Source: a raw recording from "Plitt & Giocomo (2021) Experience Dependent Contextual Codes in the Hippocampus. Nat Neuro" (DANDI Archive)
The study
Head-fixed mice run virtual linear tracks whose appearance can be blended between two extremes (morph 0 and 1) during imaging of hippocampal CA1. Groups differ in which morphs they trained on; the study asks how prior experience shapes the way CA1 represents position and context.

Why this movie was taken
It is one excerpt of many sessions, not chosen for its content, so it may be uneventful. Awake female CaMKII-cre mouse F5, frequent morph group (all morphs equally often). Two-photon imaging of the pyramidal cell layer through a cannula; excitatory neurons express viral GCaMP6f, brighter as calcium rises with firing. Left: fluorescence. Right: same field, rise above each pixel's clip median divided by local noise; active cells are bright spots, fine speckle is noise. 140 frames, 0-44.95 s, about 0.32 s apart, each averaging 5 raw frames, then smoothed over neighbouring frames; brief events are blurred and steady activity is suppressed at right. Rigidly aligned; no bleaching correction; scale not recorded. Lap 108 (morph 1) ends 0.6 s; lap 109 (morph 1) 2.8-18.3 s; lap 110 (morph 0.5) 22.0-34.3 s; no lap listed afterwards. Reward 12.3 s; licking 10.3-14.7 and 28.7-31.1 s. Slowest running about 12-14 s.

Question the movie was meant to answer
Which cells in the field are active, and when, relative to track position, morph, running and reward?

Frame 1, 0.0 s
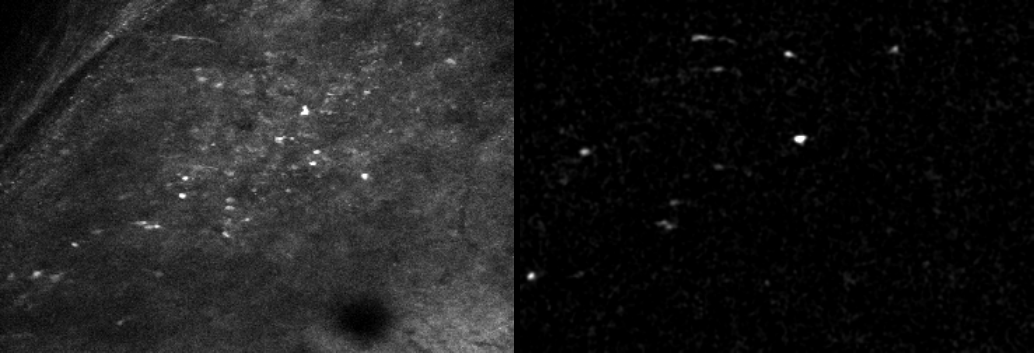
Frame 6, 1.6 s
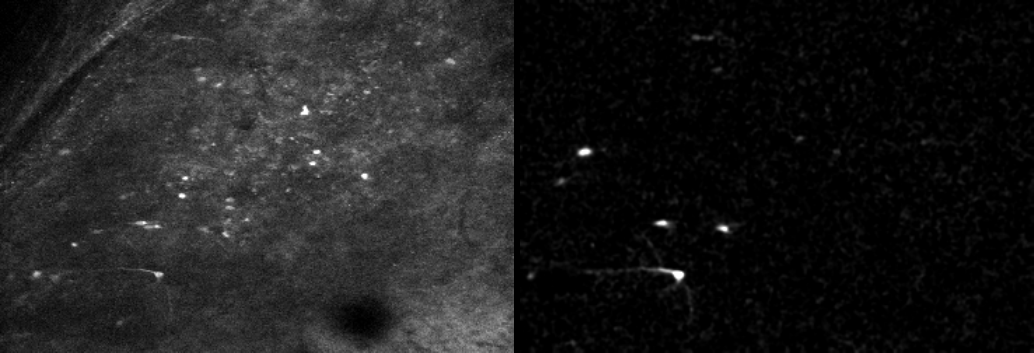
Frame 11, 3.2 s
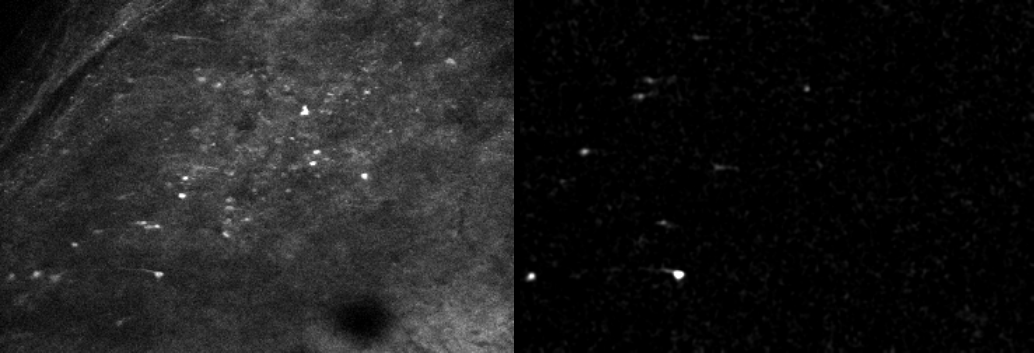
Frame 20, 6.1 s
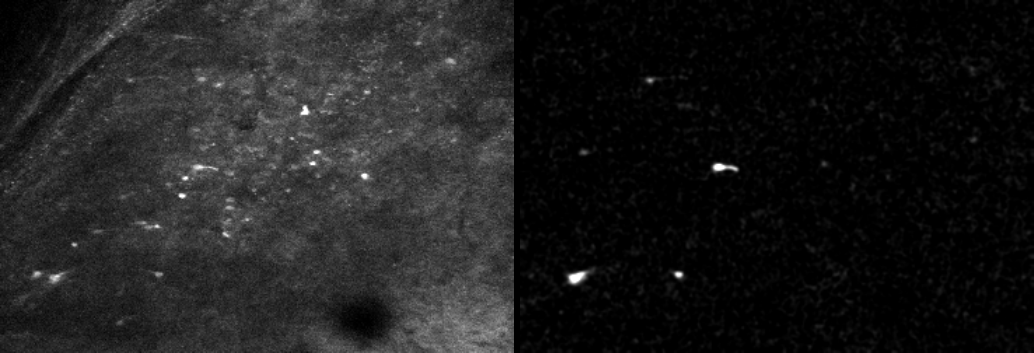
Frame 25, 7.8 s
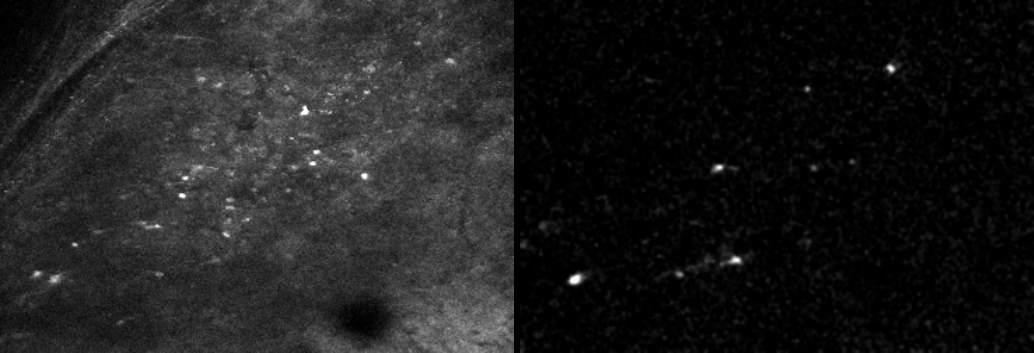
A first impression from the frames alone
A left-hand set of CA1 cells fires together again and again, including with no lap or licking listed. Seen: at least four of the same sites light together after lick onset on lap 110 (about 29-31 s), at about 37-38 s and at about 43-44 s, with different relative strengths. Newly noticed by matching sites: the strongest neuron also appears to be the left member of the lower pair lit at about 0-3.6 s. It and a small neighbour just above it are both faintly lit at 0.0 s and 11.3 s and again at 37.2 s, so part of the set may recur in up to five episodes. Inference: shared input, an internally recurring state or a position on an unlisted lap could gather them. Running at the later episodes makes ripples unlikely. The varying strengths fit a loose assembly better than one fixed place field.

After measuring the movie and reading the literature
Three memory-area cells light together three times
In one 45-second clip of a running mouse, three of about 98 detected hippocampal cells, with a fourth clearly joining twice, lit together at a place where the mouse licked and then twice more while it ran with no lap listed; the cause was not testable.

The test that matters, coactivity after position, speed and licking are modelled, cannot be run on one 45 s clip. What follows is therefore an observation with its cause untested.

Most cells in this CA1 field light once or twice as the mouse moves along its virtual track. Three cells of about 98 do something more regular. B, C2 and E, spread over the left half, light within about a second of each other near 29.5 s, when the mouse licks about 300 cm along lap 110, and again near 37.7 and 43.6 s, while it runs with no lap listed. The strongest cell, A, joins clearly in the first and last and is below threshold in the middle one. The sites match each time; E has a neighbour that is brighter at 37 s but separable.

Against independent firing, the best-trio test gives p=0.003, or 0.007 if the hand-added cell E is left out. A test on cells picked from the first episode alone gives p=0.004 with E, but 0.036 to 0.10 without it at the same and stricter thresholds, and a pair count gives p=0.057. So the grouping is likely real and not strongly proven. Landmarks stay sharp, so focus change is not the source. Frame averaging widens events, so spike synchrony cannot be claimed.

The first reader's larger claim fails: earlier episodes hold only A and its small neighbour, D joins strongly once, and C1 misses the first episode.

Why these cells meet is open. Goal or place input is the simplest thread: the first episode is at a licking zone, and in another session of this mouse B's site lit near reward on one lap and weakly on another. The other three did not follow, so the set repeats in 0 of 1 movie where it could be sought. An unlisted lap could explain the last episode but not also the one at 37.7 s without a second field. Distances of 347 and 230 cm between episodes fit no fixed odometer. Few other goal-zone cells return, which suits a loose subset. Slowing or licking alone fails, since lap 109 had both without B, C2 or E.

Coordinated CA1 firing outside fields during movement is known (PMC8494358), and internally recurring sequences are reported in a paper I could not open (PMC4622933). What is left is a small example. The source paper was not readable, so what the mouse saw after 34.3 s is unknown. The recording runs on for about three minutes (frame numbers); whether the trio returns there would settle much of this.

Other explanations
1. Internally grouped assembly or recurring sequence while running (about 17%). For: a subset returns without the rest, at unequal distances and times. Against: three episodes, one clip, 0 of 1 registrable movie; varying strength is normal for place fields; the display after 34.3 s is unknown.
2. Chance meeting of sparse multi-event cells after post-hoc choice (about 13%). For: p=0.057 in the pair count, 0.10 in the strict held-out test without E, and 254 reached p=0.048 too. Against: p=0.003-0.012 in trio tests.
3. Shared speed, arousal or unrecorded licks (about 8%). For: slowing at 29-31 and after 43 s. Against: 37.7 s is at fast running; lap 109 slowing and licking gave no B, C2 or E.
4. Motion, axial shift or crosstalk (about 2%). Against: steady landmark gain, sites far apart, ring-corrected traces.
Ripples: unlikely by inference from running; no field potential exists.

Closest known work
Nearest opened: PMC8494358 (passages). Same: CA1 cells coordinated outside their fields during movement, pairs sharing fields expected to be coactive. Differs: isolated spikes within theta cycles, not calcium events about 2 s wide. What is left as new is only an example: a subset recurring off the listed laps.
PMC12229891 (passages): goal- and space-referenced CA1 cells in head-fixed mice. Same: reward-linked fields. Differs: no off-lap recurrence.
PMC5321734 (passages): deep CA1 cells with several landmark-linked fields; would explain repeats if cues were still shown.
PMC10712950 (passages): time and distance cells, rats on a treadmill.
PMC4068307 (passages): field drift in darkness, not always in register.
PMC4622933 (not readable; title): internally recurring hippocampal sequences; from memory, CA1 sequences recurring during cue-free running. A lead only, and probably the closest.

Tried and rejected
- Five recurrences of the whole set: rejected.
- First group test wrongly used D for E and counted B's dendrite as a cell; redone.
- E as two cells: a neighbour does fire at 36-37 s, but E fires too.
- Fixed run distance or interval: unequal.
- Full lap repeat after 34.3 s: matches are patchy and mostly carried by the set; the measure shows faint lap diagonals in rec_15970256.
- Removing hand-picked E: trio result holds, held-out result weakens.
- Drift and focus.

